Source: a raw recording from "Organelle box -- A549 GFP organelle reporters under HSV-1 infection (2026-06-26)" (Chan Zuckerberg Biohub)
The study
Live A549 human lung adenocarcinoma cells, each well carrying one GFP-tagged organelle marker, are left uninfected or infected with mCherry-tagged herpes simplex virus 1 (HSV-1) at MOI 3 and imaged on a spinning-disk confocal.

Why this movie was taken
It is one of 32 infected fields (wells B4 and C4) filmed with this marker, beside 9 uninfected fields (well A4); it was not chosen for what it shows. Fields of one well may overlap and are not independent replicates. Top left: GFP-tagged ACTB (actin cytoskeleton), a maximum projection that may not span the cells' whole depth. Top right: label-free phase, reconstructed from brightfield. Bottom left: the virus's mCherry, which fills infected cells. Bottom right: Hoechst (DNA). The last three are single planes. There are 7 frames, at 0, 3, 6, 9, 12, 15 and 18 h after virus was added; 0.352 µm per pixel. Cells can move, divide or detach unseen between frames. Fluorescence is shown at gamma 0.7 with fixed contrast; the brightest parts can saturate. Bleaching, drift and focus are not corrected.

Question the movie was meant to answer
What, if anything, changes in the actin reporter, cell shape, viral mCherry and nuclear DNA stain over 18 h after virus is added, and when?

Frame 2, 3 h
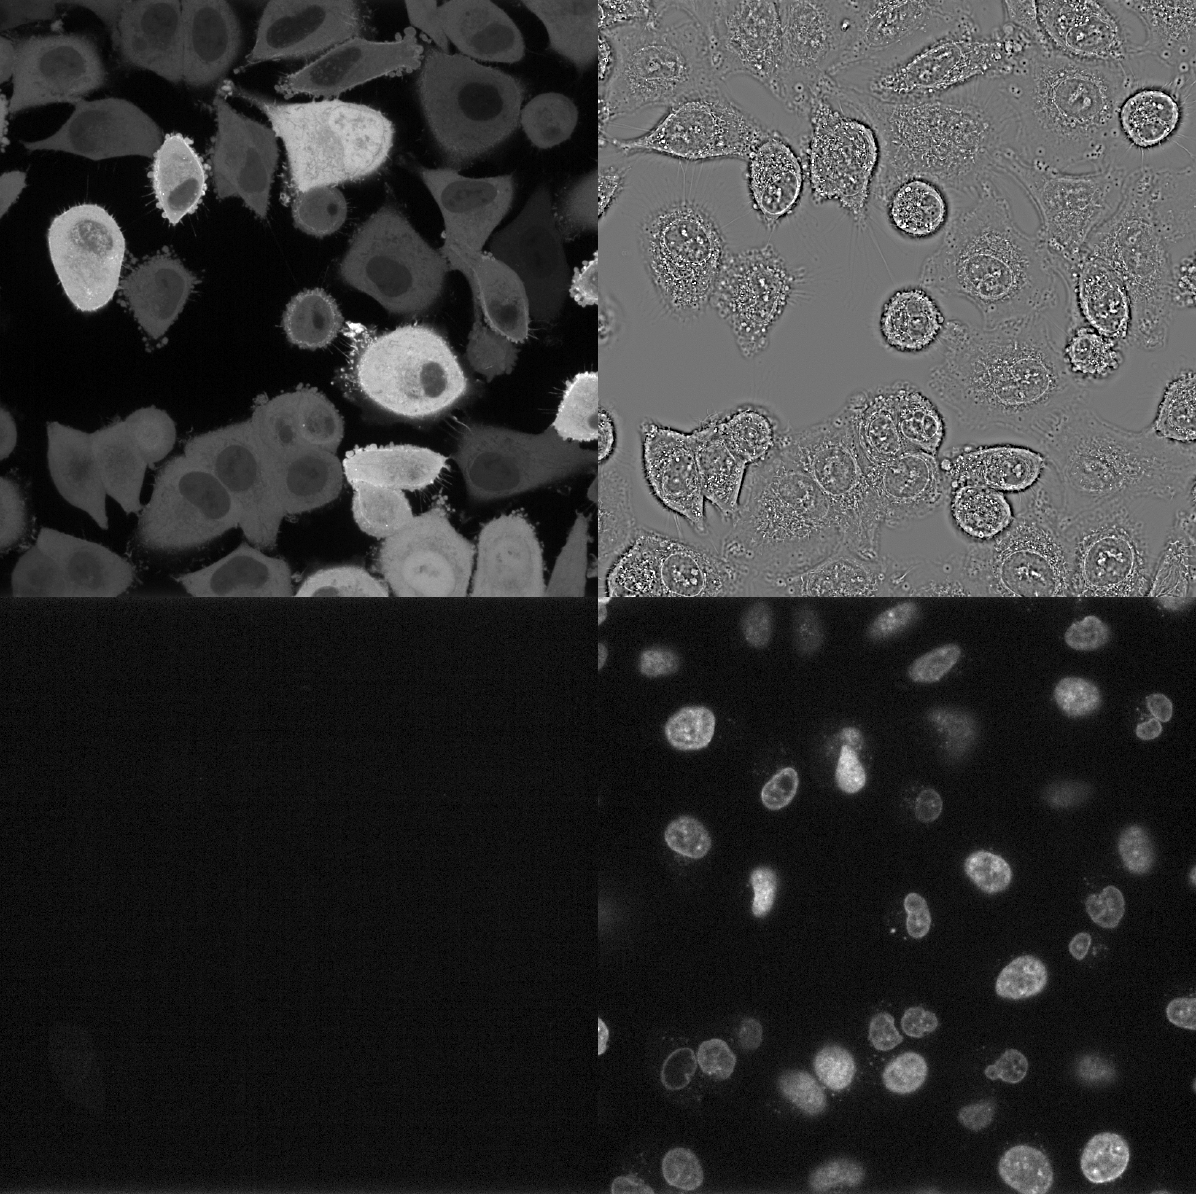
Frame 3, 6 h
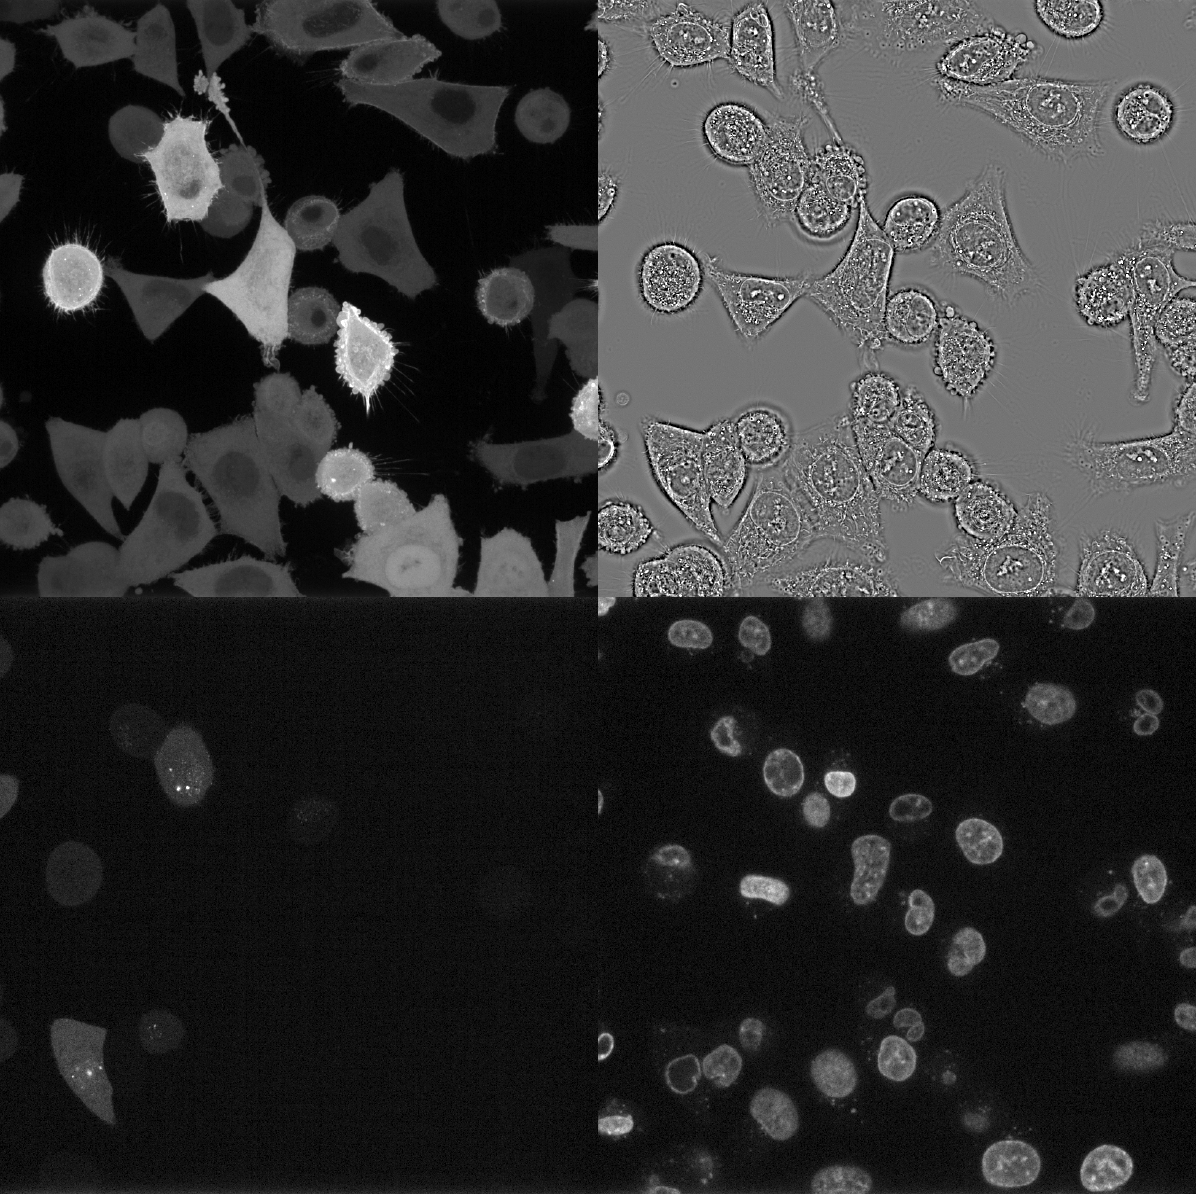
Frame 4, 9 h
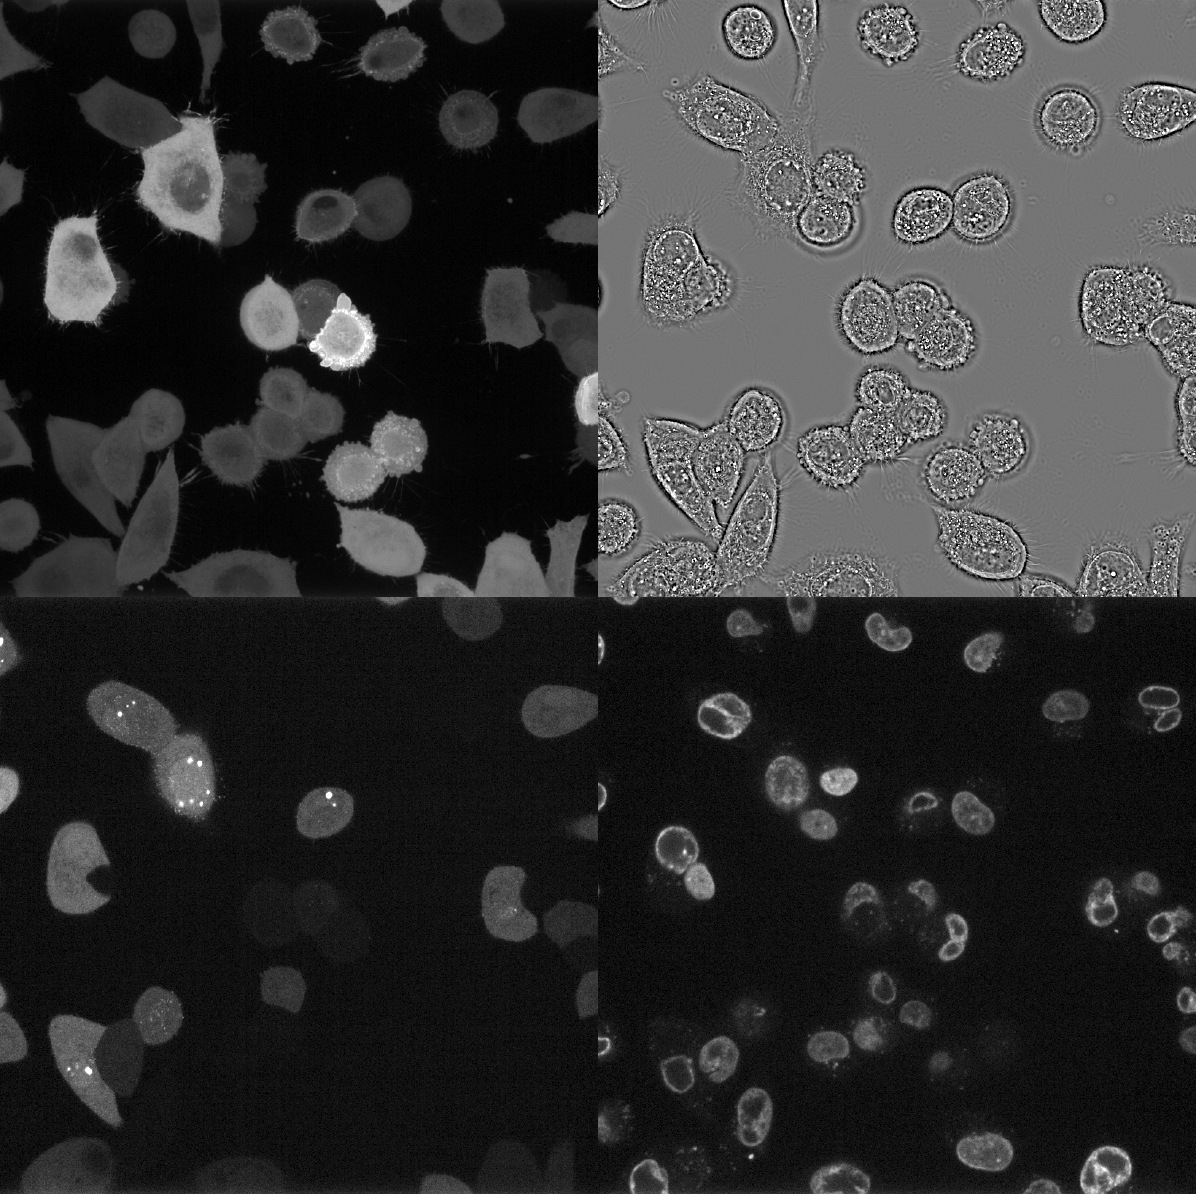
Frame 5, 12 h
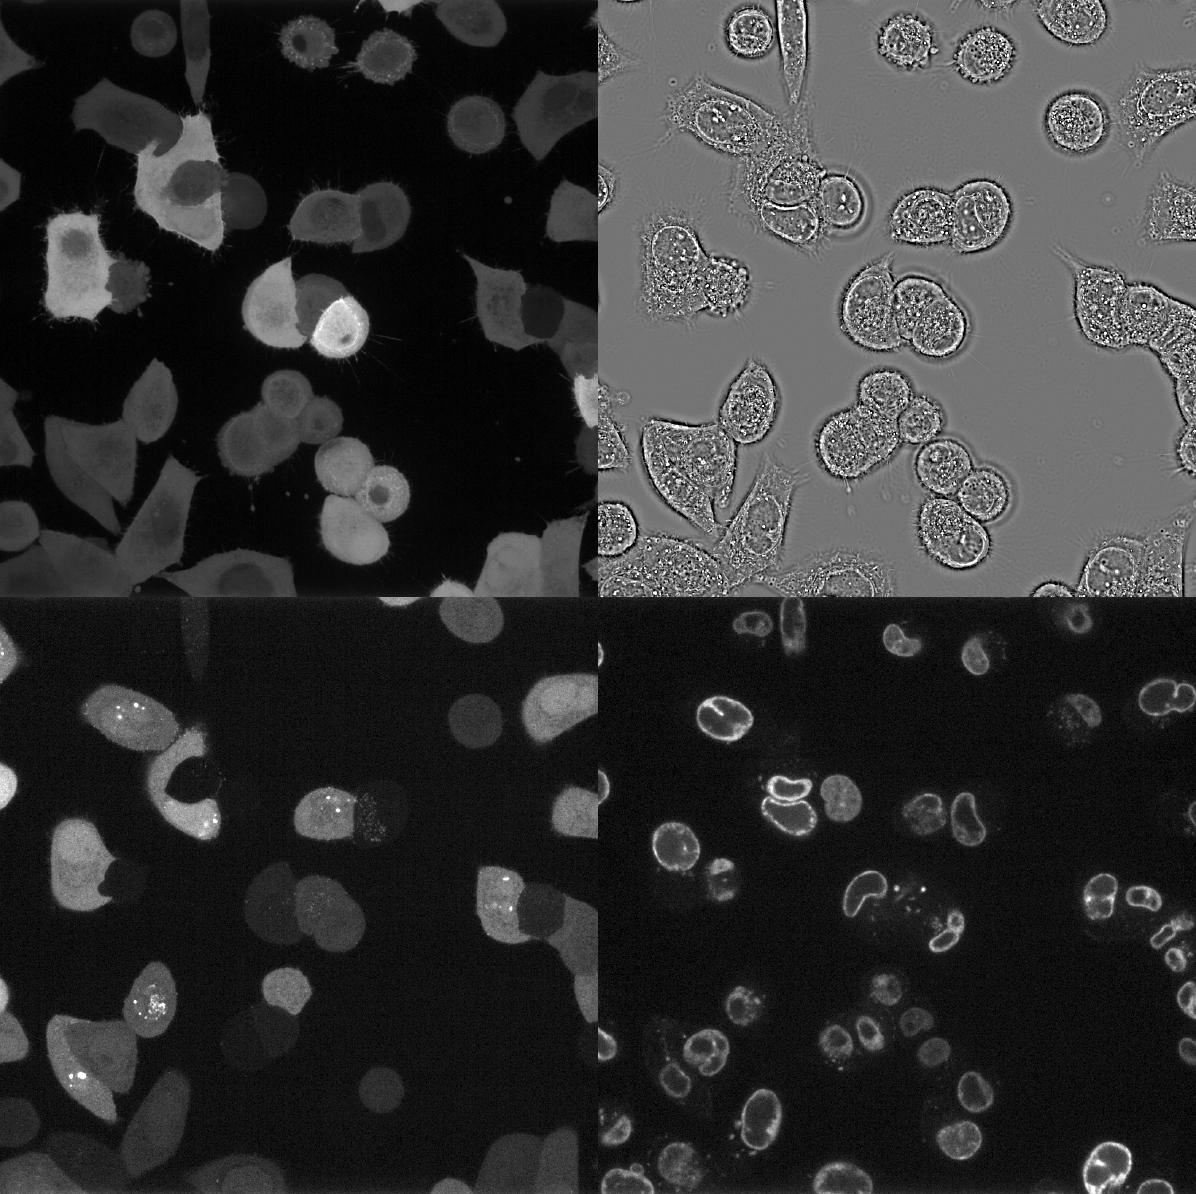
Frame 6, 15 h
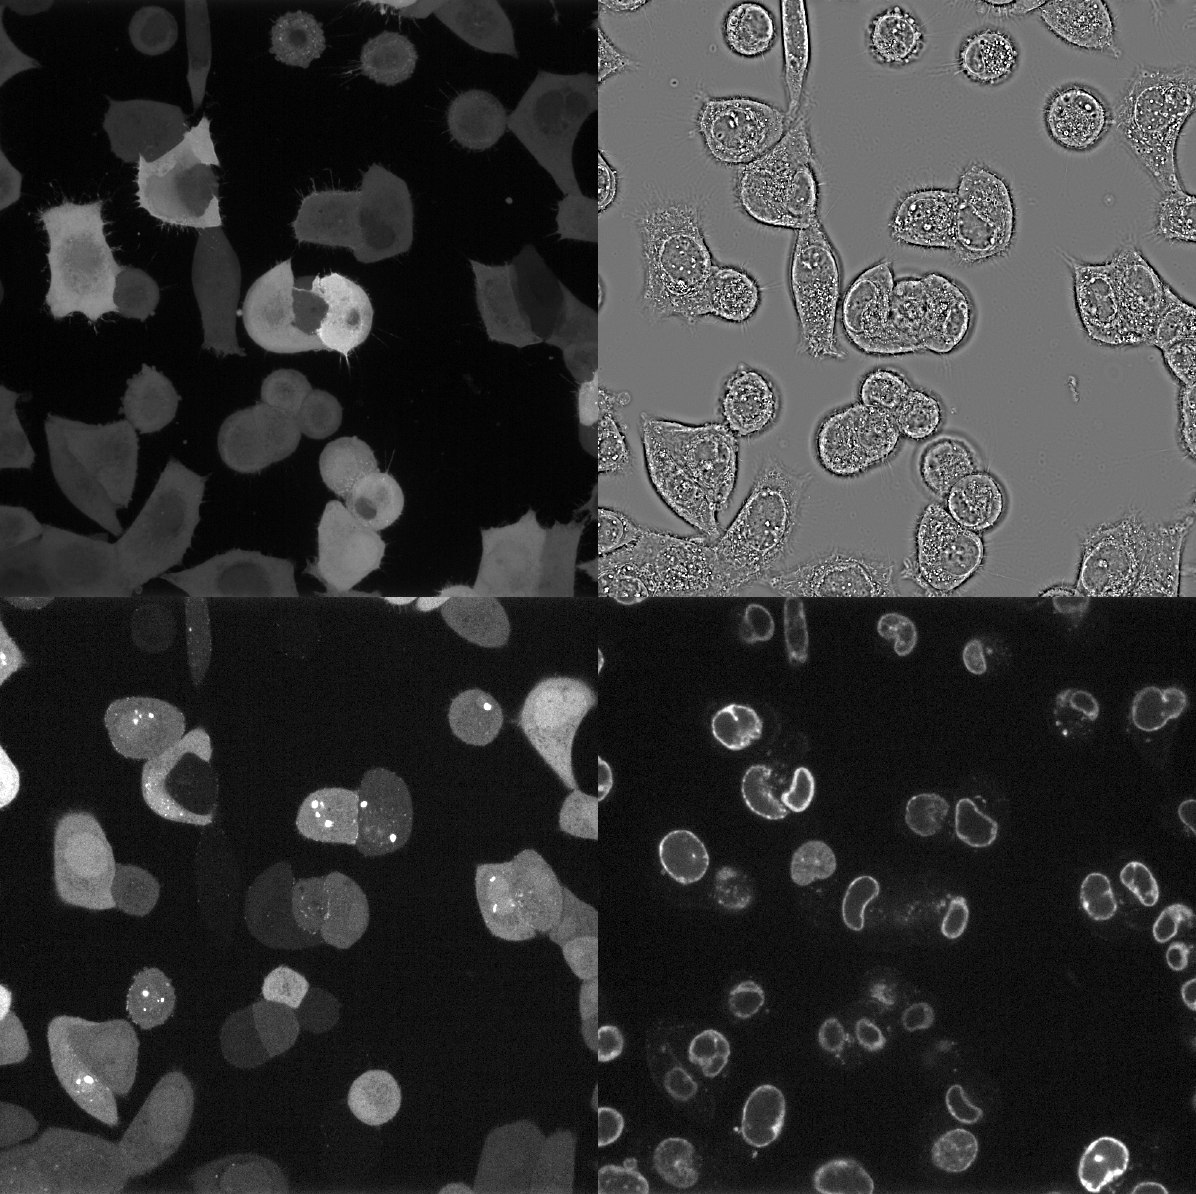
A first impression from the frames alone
Strong chromatin margination in cells with little or no viral mCherry. The spiky cell's nucleus is rimmed at 3 h with mCherry at background. Late on, one of the brightest Hoechst rims in the field appears to belong to a flat cell at the lower right whose mCherry stays near background, so squeezing by neighbours or rounding does not easily explain it. Viral replication compartments are known to displace chromatin. Here the nuclear program may run ahead of, or without, reporter accumulation, perhaps in cells with reporter-defective genomes or blocked late expression. The cause is inference.

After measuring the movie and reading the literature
Nuclear DNA rims sometimes precede viral red signal
In herpes-infected cells the host DNA is pushed to the edge of the nucleus at about the time the virus's red reporter appears; in 7 of 68 tracked cells the rim was seen one frame (3 h) earlier, and of 12 rimmed cells found dark, 10 clearly turned red later and one stayed dark.

Tests first that could not be run: replication compartments, late proteins and viral genomes were not imaged, and the reporter's promoter is not given. The cause is therefore untested. What is seen is the order of a Hoechst rim and an mCherry signal, every 3 h, in four infected fields from two wells and two uninfected fields.

Rims accompany infection. Nuclei with a rim/centre ratio above 1.5 rise from 8 of 117 at 3 h to 84 of 115 at 18 h; among 277 control nuclei the highest value was 1.53. Control nuclei are blurrier, and equal blur would hide many infected rims, so the control contrast is somewhat overstated.

The reader's named cells split. The spiky cell supports it: rim 1.9 at 3 h with mCherry at or barely above background, then bright at 6 h. The flat lower-right cell does not: its mCherry rises from 6 h, before or with its rim, and is dim only beside its neighbours. The trio cell and the cell beside the spiky cell are weak, at 8-12 units, but far above the control p99 of 0.80.

Across fields, dark rimmed nuclei are early and transient: 4/8, 6/24, 1/49, 2/67, 0/79, 0/84 from 3 to 18 h. They are 12 tracks; 10 clearly became red, one doubtfully, one did not. In 68 tracks the rim came first in 7, together in 32 and second in 22. Image strips show all 7, but two are borderline in mCherry and one later loses its rim. All 7 are in well C4, and the number runs from 0 to 28 with the cut-offs, so rim-first is not a robust rule.

The one exception, in C_4_9, has rim/core 2.2-3.1 and mCherry equal to local background at 12-18 h. Its 9-12 h identity is inferred, its nucleus is dim and segmentation missed it late on, so the zeros at 15-18 h are not exhaustive. A ring search refound it but was too unspecific to count others.

Could processing have made this? Hoechst and mCherry are single planes, so no projection is involved; GFP's projection affects only cell outlines. Gamma was inverted; compression, a missed plane and a detection floor could delay apparent mCherry onset, and a 3 h interval cannot order events within a frame. GFP bleed-through is too small to make the weak signals.

The simplest account, inferred, is ordinary margination with a variable reporter. Concurrent compartment growth and margination are published (PMC6832731), as are variable reporters and infected cells lacking a late reporter. No source paper exists. Little is left as new beyond this count and one unexplained cell.

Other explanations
1. Nuclear program without reporter (defective genome, late block): about 8%, at most 1 of 12 dark rimmed tracks. For: C_4_9 cell, rim/core 2.4, 3.1, 2.2 at 12-18 h with mC 4.84 vs 5.05±0.28, 5.85 vs 5.64±0.26, 5.68 vs 5.45±0.37. Deciding test (ICP4/ICP8/late protein, genome FISH) cannot be run here.

2. Stress or pre-apoptotic condensation: plausible for that cell; PMC6832731 calls peripheral condensation a hallmark of preapoptotic shrinkage. Not tested. Not favoured generally, since 10 of 12 turn positive.

3. Misregistration or missed mCherry plane: rejected for the spiky, lower-right and trio cells, whose outlines match. Less likely for the C_4_9 cell, as a touching cell shows nuclear mCherry in the plane, but not excluded.

4. Focus/rounding: raises 3 h medians from about 0.85 to 1.0 and may contribute to rims near the 1.5 cut-off, where several dark cases lie (1.5-1.8). Rims above 2 with empty centres were not seen in the 277 control nuclei, though control blur limits that.

5. GFP bleed-through: mC 0.17 at high vs 0.00 at low GFP, slope 0.002 per grey level; far too small for mC 8-26.

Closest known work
Nearest: PMC6832731 (opened): live EYFP-ICP4 HSV-1 with Hoechst in Vero cells; chromatin moves to the periphery as compartments enlarge after about 4 h, later in B cells. Same: margination and rough timing. Differs: immediate-early reporter inside compartments; no reporter-dark rimmed cells in the passages read.

PMC5378911 (opened in part): marginalised chromatin and egress channels; no reporter discordance in the passages read.
PMC6570482 (opened in part): ICP4-YFP varies about 100-fold, with variable onset and abortive cells; no rim measure in the passages read.
PMC12153267 (opened in part): 25% of HeLa cells at MOI 5 have the ICP47 reporter but no late Venus-Us11 at 24 h; no chromatin measure in the passages read.
PMC7948757 (opened in part): ICP0/gC-mCherry timestamp virus, stages mixed at each time; no rim-versus-reporter count in the passages read.

Left as new: only a per-cell order of rim and reporter in A549, and one unexplained dark cell. Other papers were seen as search hits only.

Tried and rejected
'Late rimmed cells lack mCherry' in the main field: rejected, 0 of 21 rimmed nuclei at 18 h below control p99. Whole-object thresholding of the C_4_9 and trio nuclei merged neighbours; replaced by discs and watershed tracks. A segmentation-free ring search for missed dark rims at 12-18 h found the known C_4_9 cell at all three times, but also fired in controls and on small gaps; two candidates viewed (B_4_11 near 318,125; main near 376,84) were not dark rimmed nuclei there, the rest were not individually viewed, so it cannot give a reliable count. A fixed order is rejected: the right cell of the lower-left pair is mCherry-positive at 9 h and rimmed by 12 h.

